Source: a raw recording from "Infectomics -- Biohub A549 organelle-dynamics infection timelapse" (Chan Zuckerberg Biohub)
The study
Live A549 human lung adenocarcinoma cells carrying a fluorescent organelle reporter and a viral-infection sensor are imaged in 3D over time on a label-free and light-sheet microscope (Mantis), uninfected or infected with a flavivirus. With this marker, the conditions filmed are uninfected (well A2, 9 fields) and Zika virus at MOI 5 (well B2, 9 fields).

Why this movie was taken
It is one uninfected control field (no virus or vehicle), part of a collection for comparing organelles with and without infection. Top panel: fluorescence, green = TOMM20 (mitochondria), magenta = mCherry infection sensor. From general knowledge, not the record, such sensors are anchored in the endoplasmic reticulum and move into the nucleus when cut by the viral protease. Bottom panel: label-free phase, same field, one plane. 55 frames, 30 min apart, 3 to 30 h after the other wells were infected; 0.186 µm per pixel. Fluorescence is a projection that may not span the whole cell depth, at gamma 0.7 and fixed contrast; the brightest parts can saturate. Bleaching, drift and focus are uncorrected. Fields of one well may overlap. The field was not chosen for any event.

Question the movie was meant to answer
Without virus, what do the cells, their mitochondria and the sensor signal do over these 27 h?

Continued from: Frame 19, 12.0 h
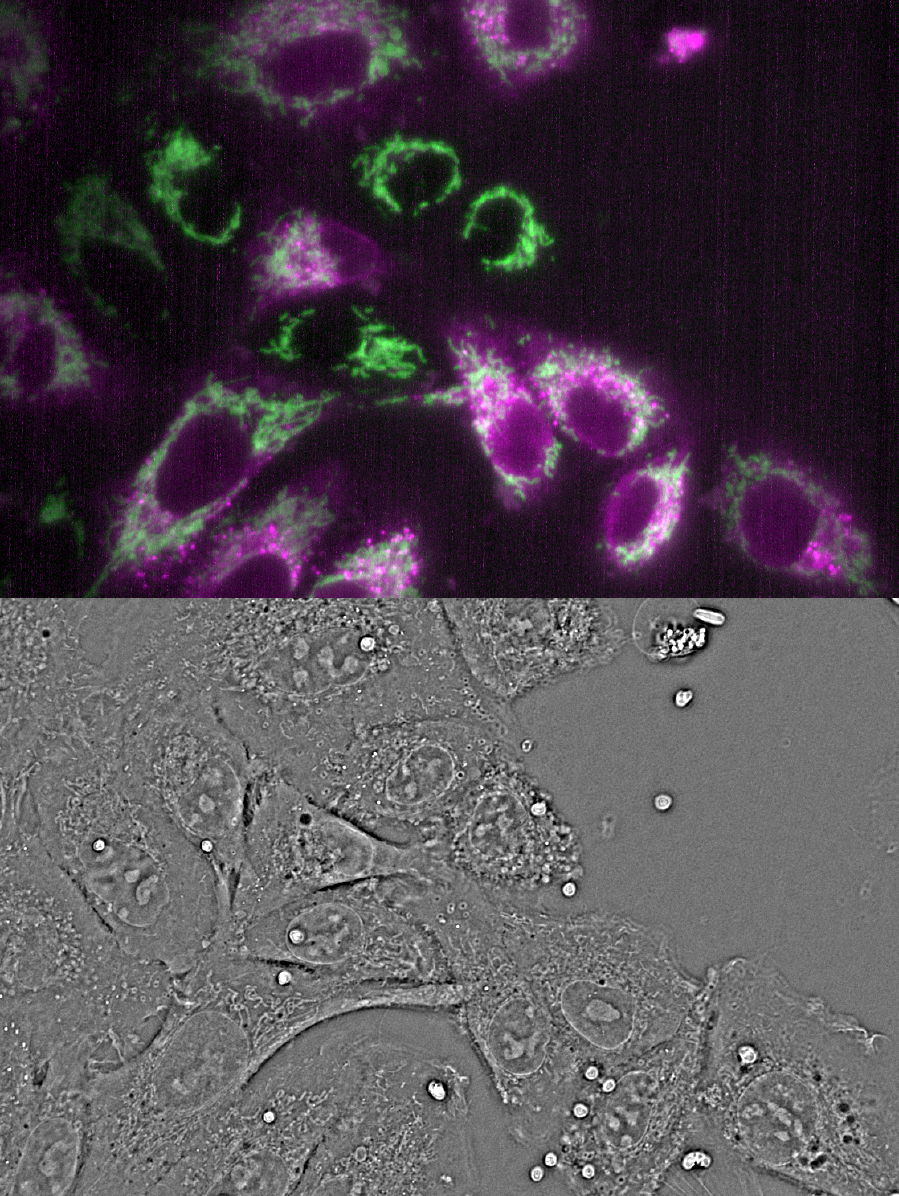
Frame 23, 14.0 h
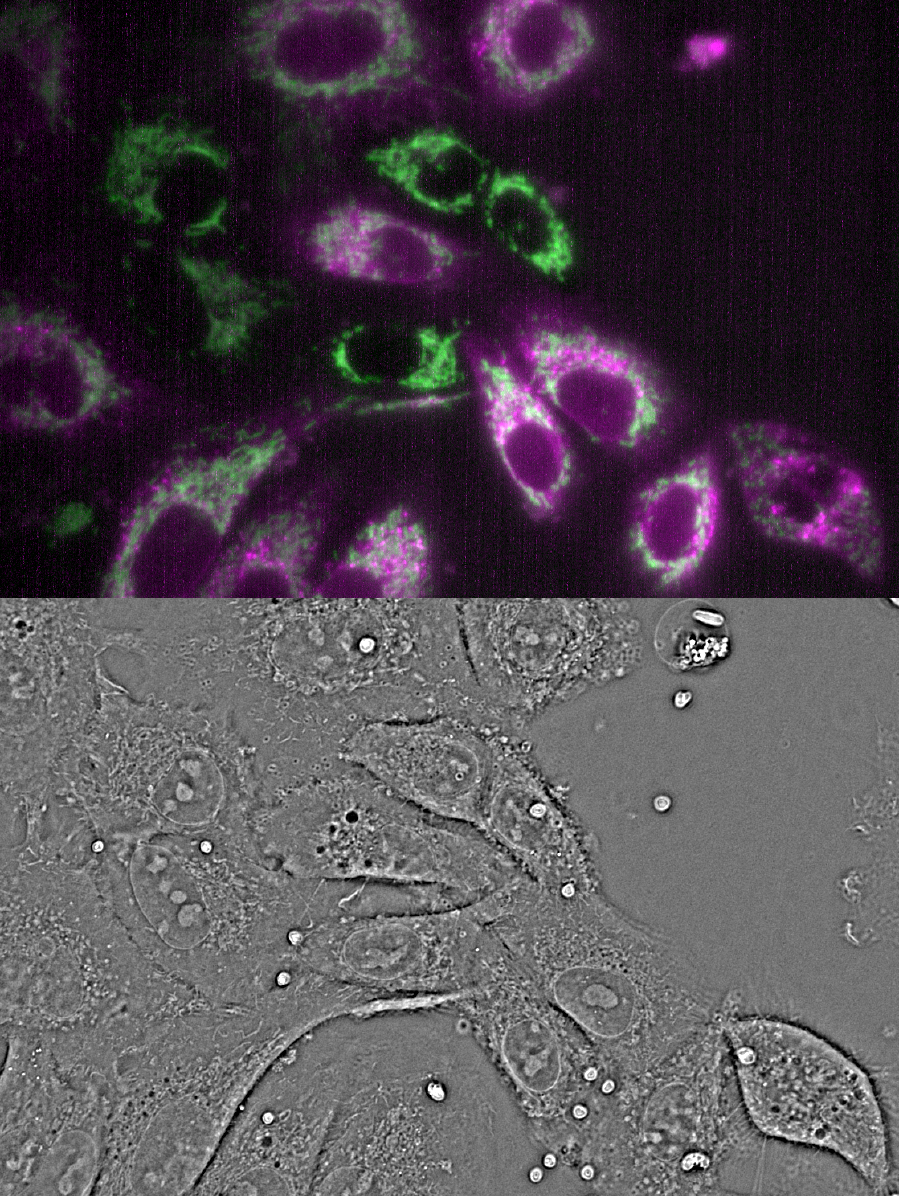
The sensor-bearing cell at the edge of the island, beside the third division's daughters, has probably entered mitosis, the fifth here. It is still spread around a large, smooth nucleus at 13.5 h. By 14.0 h it has contracted into a thick body on retraction fibres, its nuclear outline is gone, and its TOMM20 is broken into short pieces. The uniform mCherry haze of its nucleus has become an irregular dark patch with puncta encroaching on it, which would fit envelope breakdown and chromosomes excluding the sensor. Plain contraction is not ruled out until a plate or cleft appears.

The migrant keeps changing shape: it pulls in its tapered end by 12.5 h, then re-extends it between its neighbours, nucleus now leading and mitochondria on both sides. The newest sensor-poor sisters converge and elongate side by side. The elongated cell's body draws back from its mitochondria-filled process, which thins but holds, so its far adhesion probably bears tension.

The sensor-bright neighbour's nuclear mCherry falls back by 12.5 h and is near its 11.0 h level at 14.0 h. The rise was therefore brief, which argues against ongoing sensor release.

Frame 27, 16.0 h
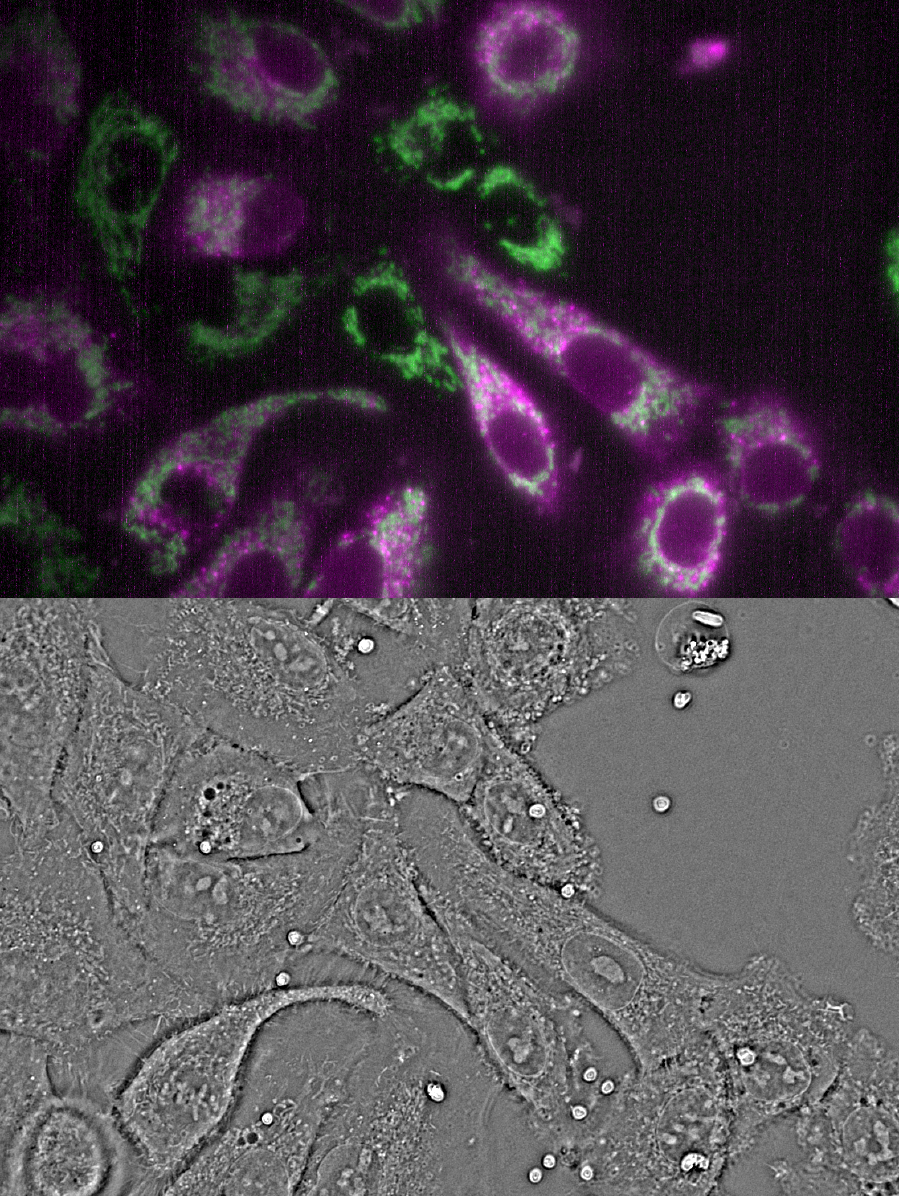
The edge cell completes mitosis, confirming the fifth division. By 14.5 h two rounded daughters meet at a cleft, and by 16.0 h both are flat, their nuclei again smooth hazes clear of puncta. The irregular dark patch at 14.0 h was therefore mitotic, and the sensor distribution recovers with the nuclear envelope.

A cell at the top margin makes the sixth division. At 15.0 h it pulls in on retraction fibres, its nuclear outline gone and sensor puncta inside the former nuclear area. By 15.5 h two bodies face each other across a gap, one partly out of view, each with puncta massed at its centre, and by 16.0 h the nearer daughter is flat around a smooth nucleus with several nucleoli. The elongated cell's mitochondrial process loses its far contact by 15.5 h, consistent with an adhesion under tension. By 16.0 h its body has contracted and puncta surround an irregular dark nuclear area, which suggests mitotic entry. A flat corner cell has also rounded up.

The migrant reverses, mitochondria leading and nucleus trailing, and drags a tail that shortens by 16.0 h. The upper sensor-bright neighbour elongates into the vacated space, its mitochondria streaming in. Interphase nuclei show no lasting mCherry gain.

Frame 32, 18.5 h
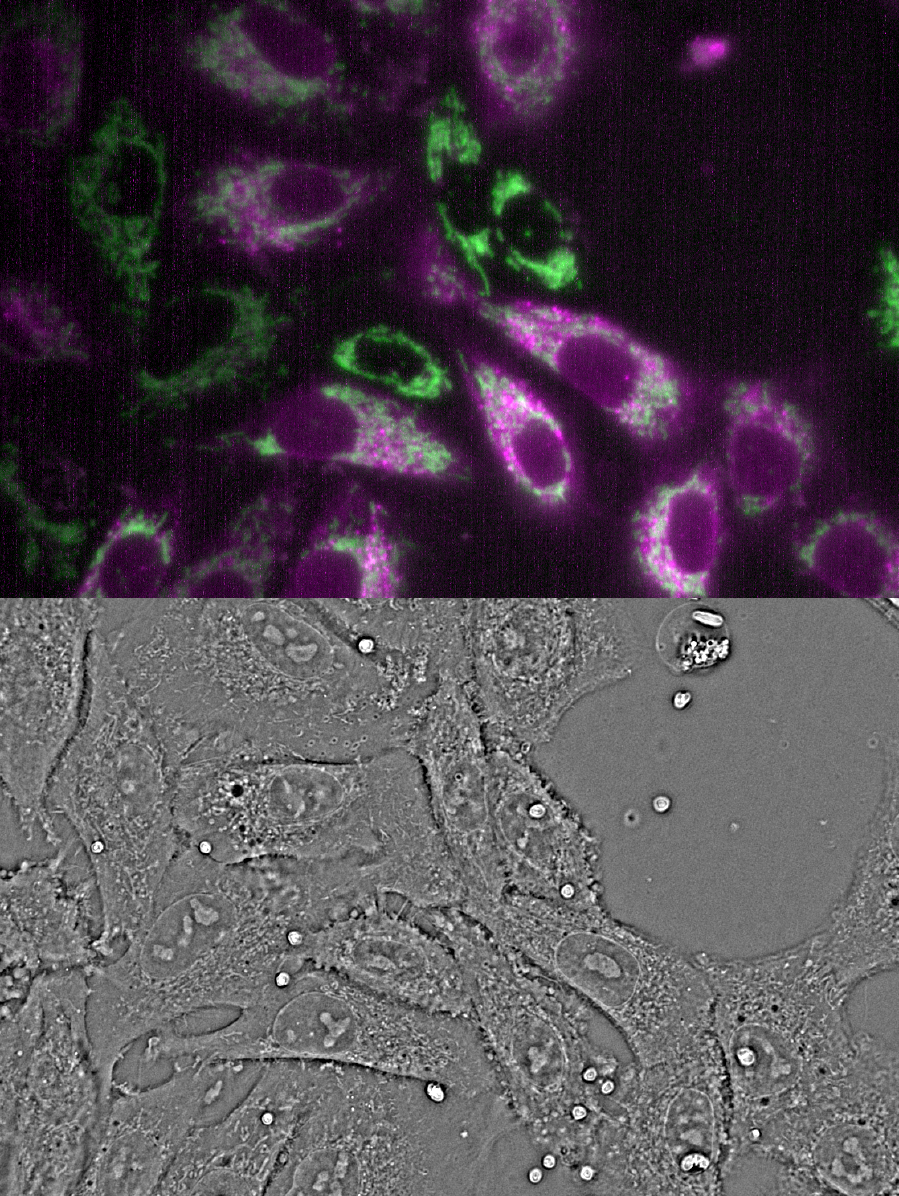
The elongated cell divides, the seventh clear division here, and the mitotic entry I suspected at 16.0 h holds up. By 16.5 h it has become two compact bodies joined by a thin strand: one keeps the mitochondria-filled process, so rounding was incomplete, and the other has sensor puncta massed at its centre. By 17.5 h the upper daughter has a smooth nuclear haze again. It moves toward the old process with mitochondria ahead and its nucleus behind, leaving retraction fibres and a thin rear extension that carries TOMM20. Both daughters spread with distinct nuclei by 18.5 h.

The migrant spreads a broad lamella back toward the sensor-poor cells, and its mitochondria redistribute around the nucleus. The nearby sensor-poor daughter turns and narrows, keeping its perinuclear ring, probably squeezed by its neighbours.

A sensor-bearing cell at the left margin has contracted, which may be mitotic rounding. Cells join around the open substrate, whose concave border suggests tensioned actin. Interphase nuclei show no lasting mCherry gain.

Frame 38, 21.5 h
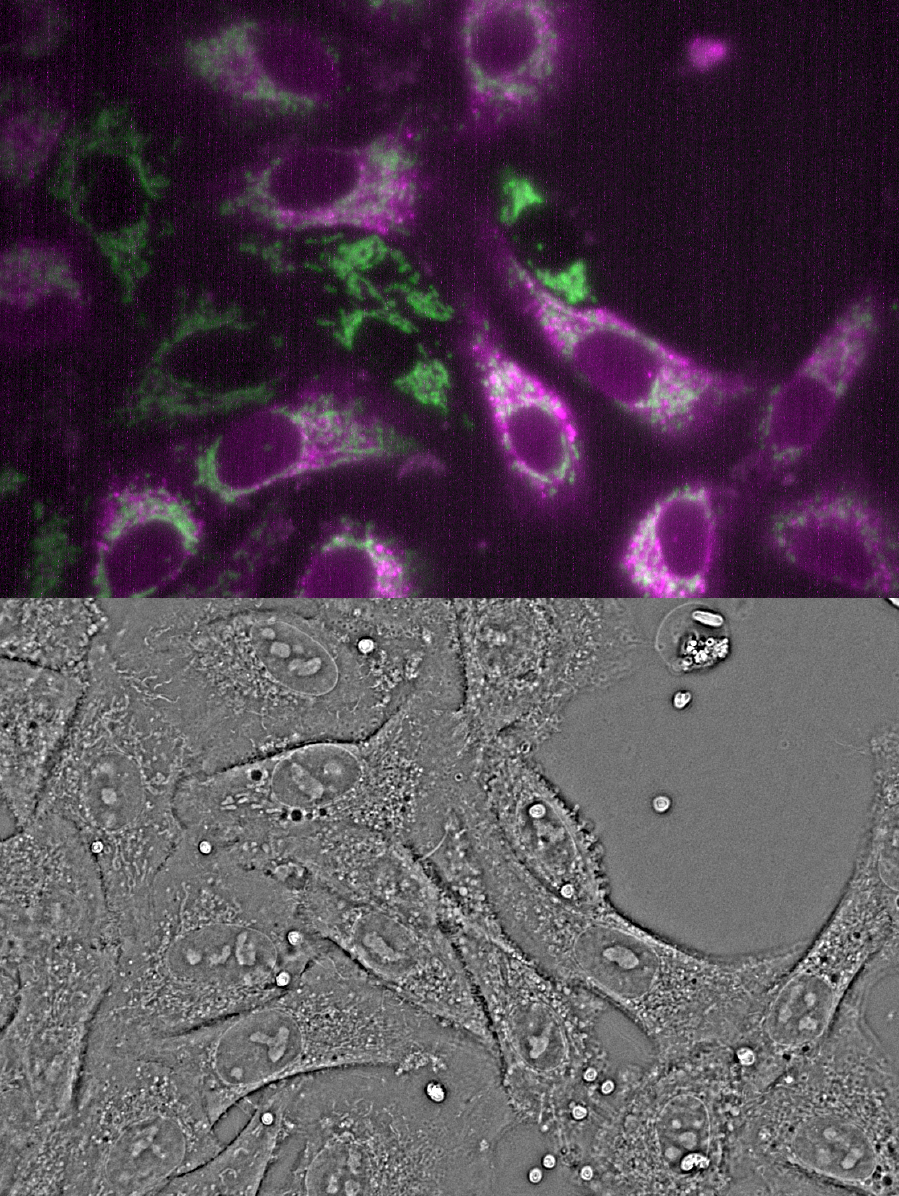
Migration and repolarisation dominate, but division continues at the field's edge. A sensor-bearing cell in the corner above the contracted left-margin cell rounds up on retraction fibres by 19.0 h. By 20.0 h a cleft separates two bodies there, both carrying TOMM20 and weak sensor, and by 20.5 h they are flattening side by side. It very probably divides, although part of it lies out of view.

The sensor-poor daughter beside the open substrate draws in its far end by 20.0 h, leaving a thin tail, then parts from its neighbour and crawls to the third sensor-poor cell, spreading against it by 21.5 h. Its mitochondria go from a compact cage around the nucleus to separated tubules as it flattens. In the neighbour left behind, the perinuclear ring opens into two caps at the nuclear ends, probably because the slender cell has little room along its sides.

The sensor-bearing cell above the vacated space shifts most of its mitochondria from one side of its nucleus to the other, suggesting its polarity reversed. Another stretches along the concave gap border, mitochondria filling its new process.

The contracted left-margin cell flattens without a clear cleft, so mitosis remains unproven there. Interphase nuclei still show no lasting mCherry gain.

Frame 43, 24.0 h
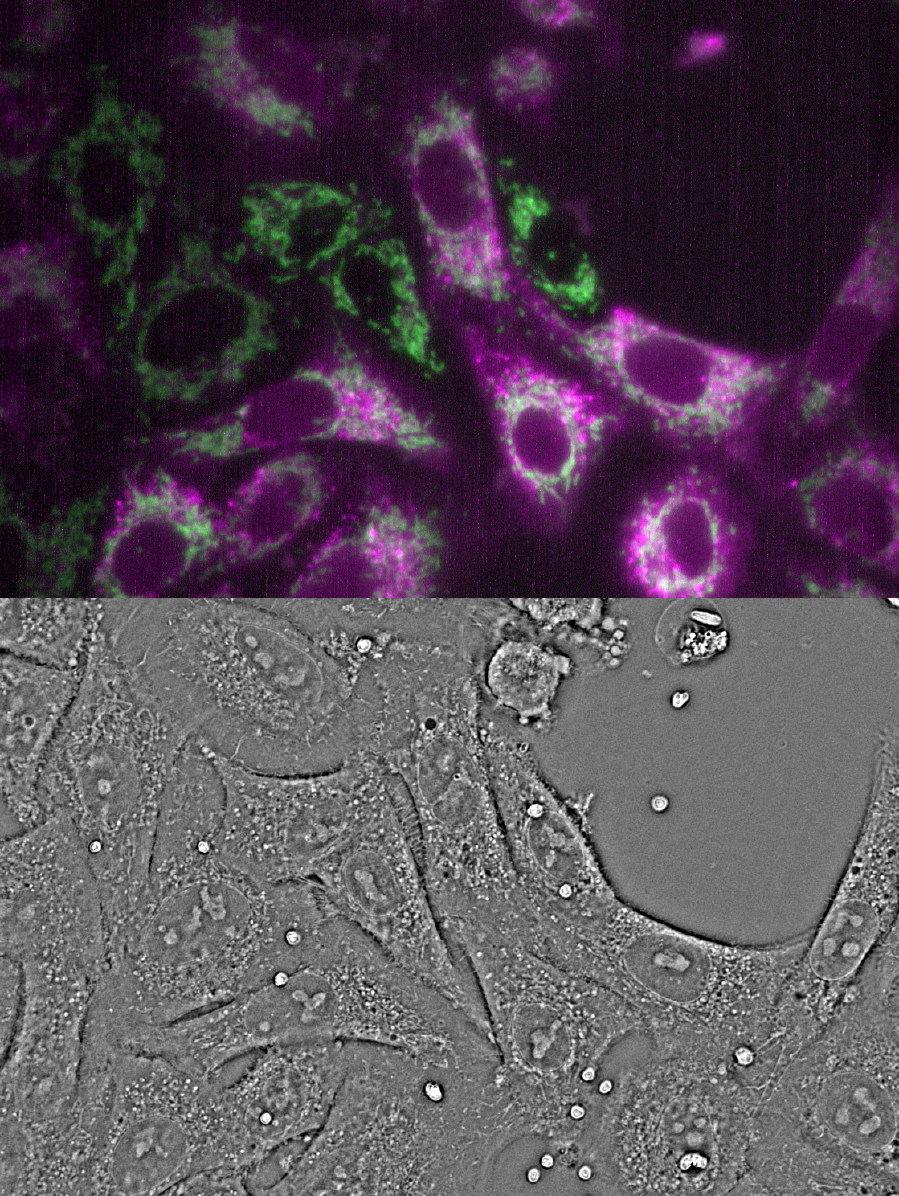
The sensor-bearing cell at the edge of the open substrate, near the top margin, probably divides. It is flat until about 23.0 h and forms a thick, smooth-edged body at 23.5 h. By 24.0 h two compact TOMM20-containing bodies lie there, one partly out of view. Their rough, blebbing surfaces are common in cells leaving mitosis, but early apoptosis can look similar, so respreading must decide.

The sensor-bearing cell above the sensor-poor pair pulls in its rear by 22.5 h, turns and wedges between that pair and the slender sensor-poor cell, its nucleus moving about 20 µm. Mitochondria lead throughout, consistent with repolarisation before the turn. The upper sensor-poor cell spreads into the space it left, suggesting released crowding.

The sensor-bright cell below broadens. Its packed mitochondria fan into longer tubules and its puncta disperse, probably as microtubules gain room. The slender cell's two mitochondrial caps begin to rejoin along its nucleus. Interphase nuclear mCherry remains unchanged.

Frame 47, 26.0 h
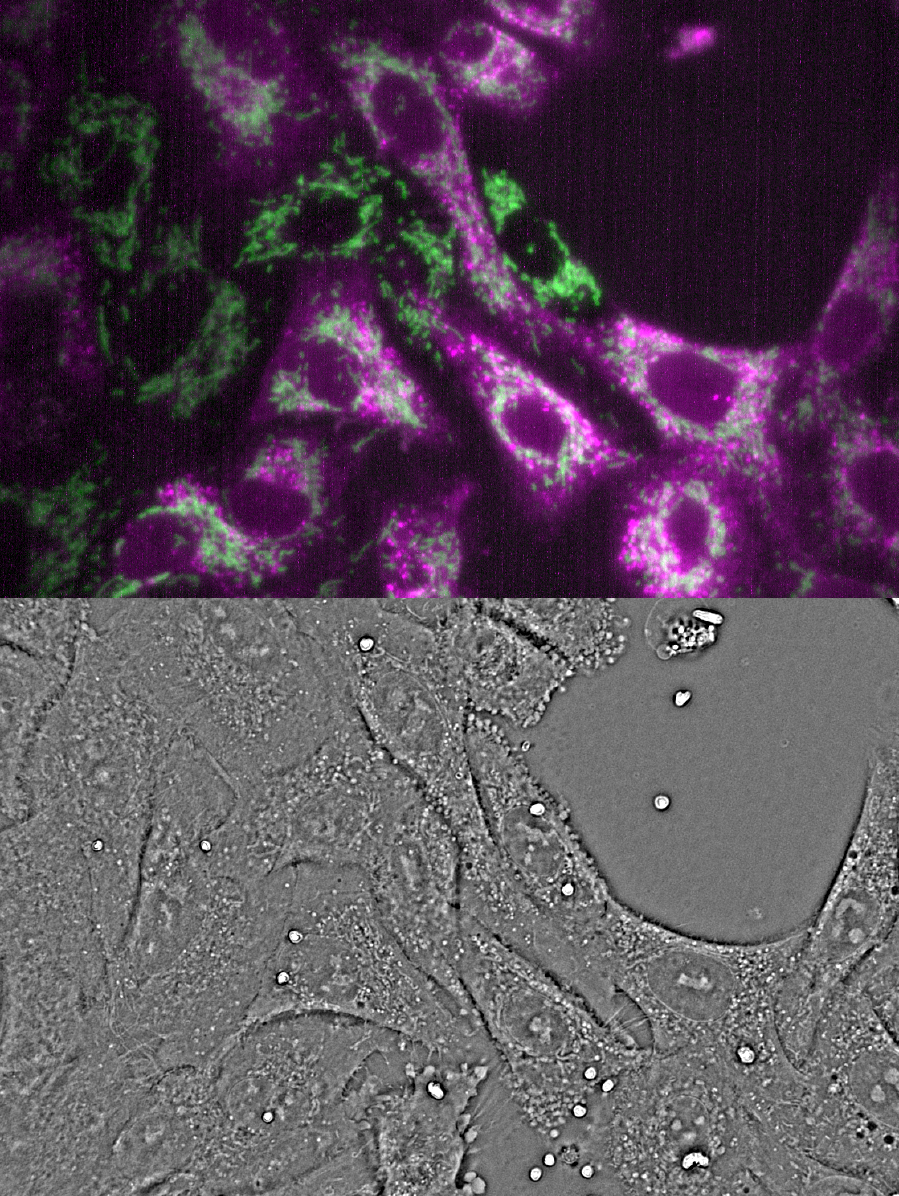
The cell near the top margin completes division, the eighth clear one. Its blebbing body flattens by 26.0 h, with a distinct nucleus, sensor puncta and extending mitochondria, which rules against the apoptosis I left open at 24.0 h.

A cell at the bottom margin contracts from flat to a smooth dome by 25.5 h, with short TOMM20 pieces scattered through it. By 26.0 h it blebs and leaves retraction fibres across newly bared substrate. No plate or cleft is seen, so mitosis and recoil both remain possible.

Elsewhere, cells repolarise quickly. The cell that had wedged beside the slender sensor-poor cell now backs out, its nucleus moving toward the top margin while its mitochondria stretch into a trailing process. The sensor-bearing cell below the sensor-poor pair withdraws its mitochondria-filled process, mostly in the last half hour, and spreads toward that pair, whose lower member narrows, probably squeezed. The sensor-bright cell's earlier broadening also reverses as it becomes a spindle. Through all this, interphase nuclear mCherry shows no clear gain.

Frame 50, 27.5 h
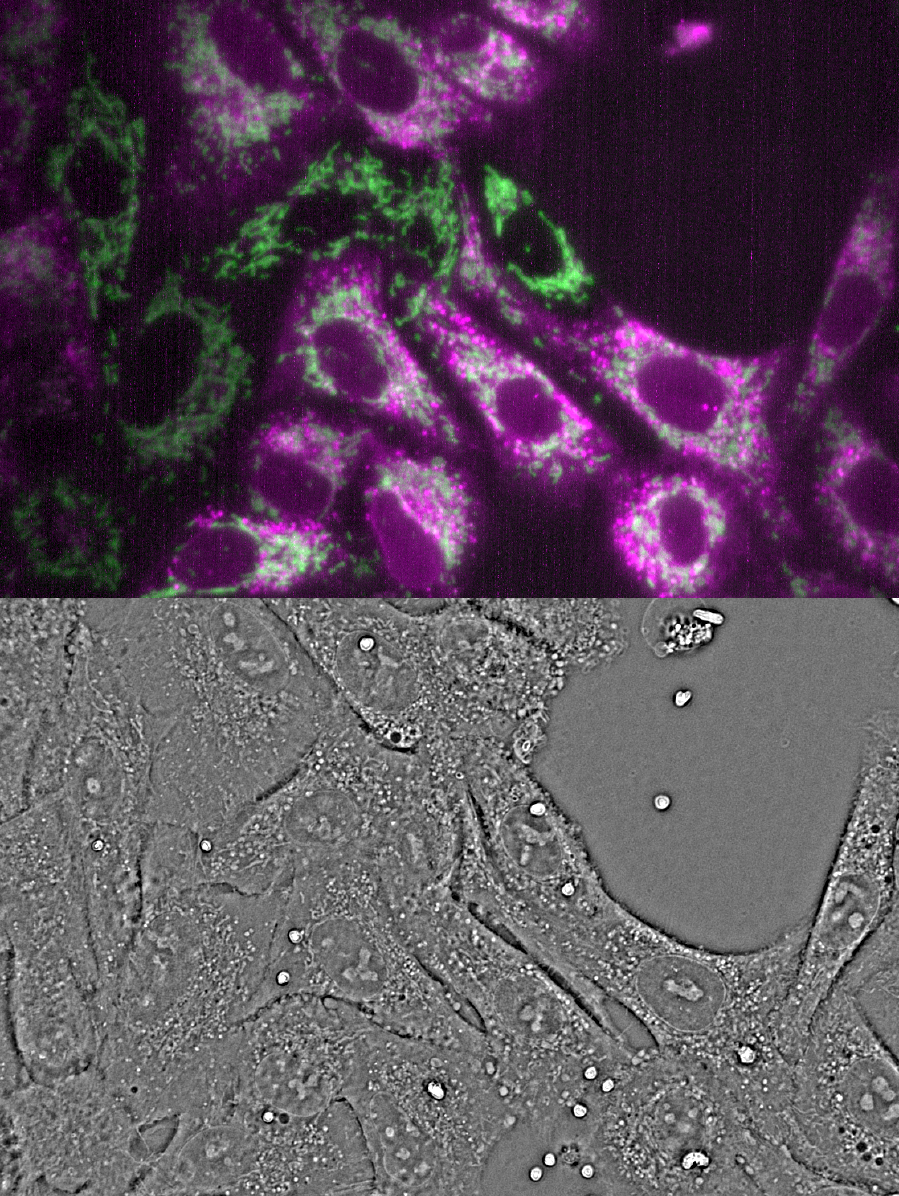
The cell at the bottom margin recovers from its contraction. It loses its blebs and starts to flatten by 26.5 h, and by 27.5 h it covers the substrate it had bared, with nucleoli visible and its mitochondria fanned to one side of a smooth nucleus. This excludes death, but no cleft or sister appears in the field, so mitosis with a sister out of view remains as possible as recoil.

The cell backing toward the top margin draws its mitochondria toward its nucleus as its trailing process thins to a strand by 27.5 h, probably through rear contraction. Sensor and mitochondria remain beyond the strand, either in a tail still attached or in a neighbour's process. The third sensor-poor cell spreads its tubules into the vacated space, and the slender cell's two caps are joined along its nucleus by 27.0 h, supporting my view that crowding shapes its network.

Interphase nuclear mCherry still shows no clear gain.

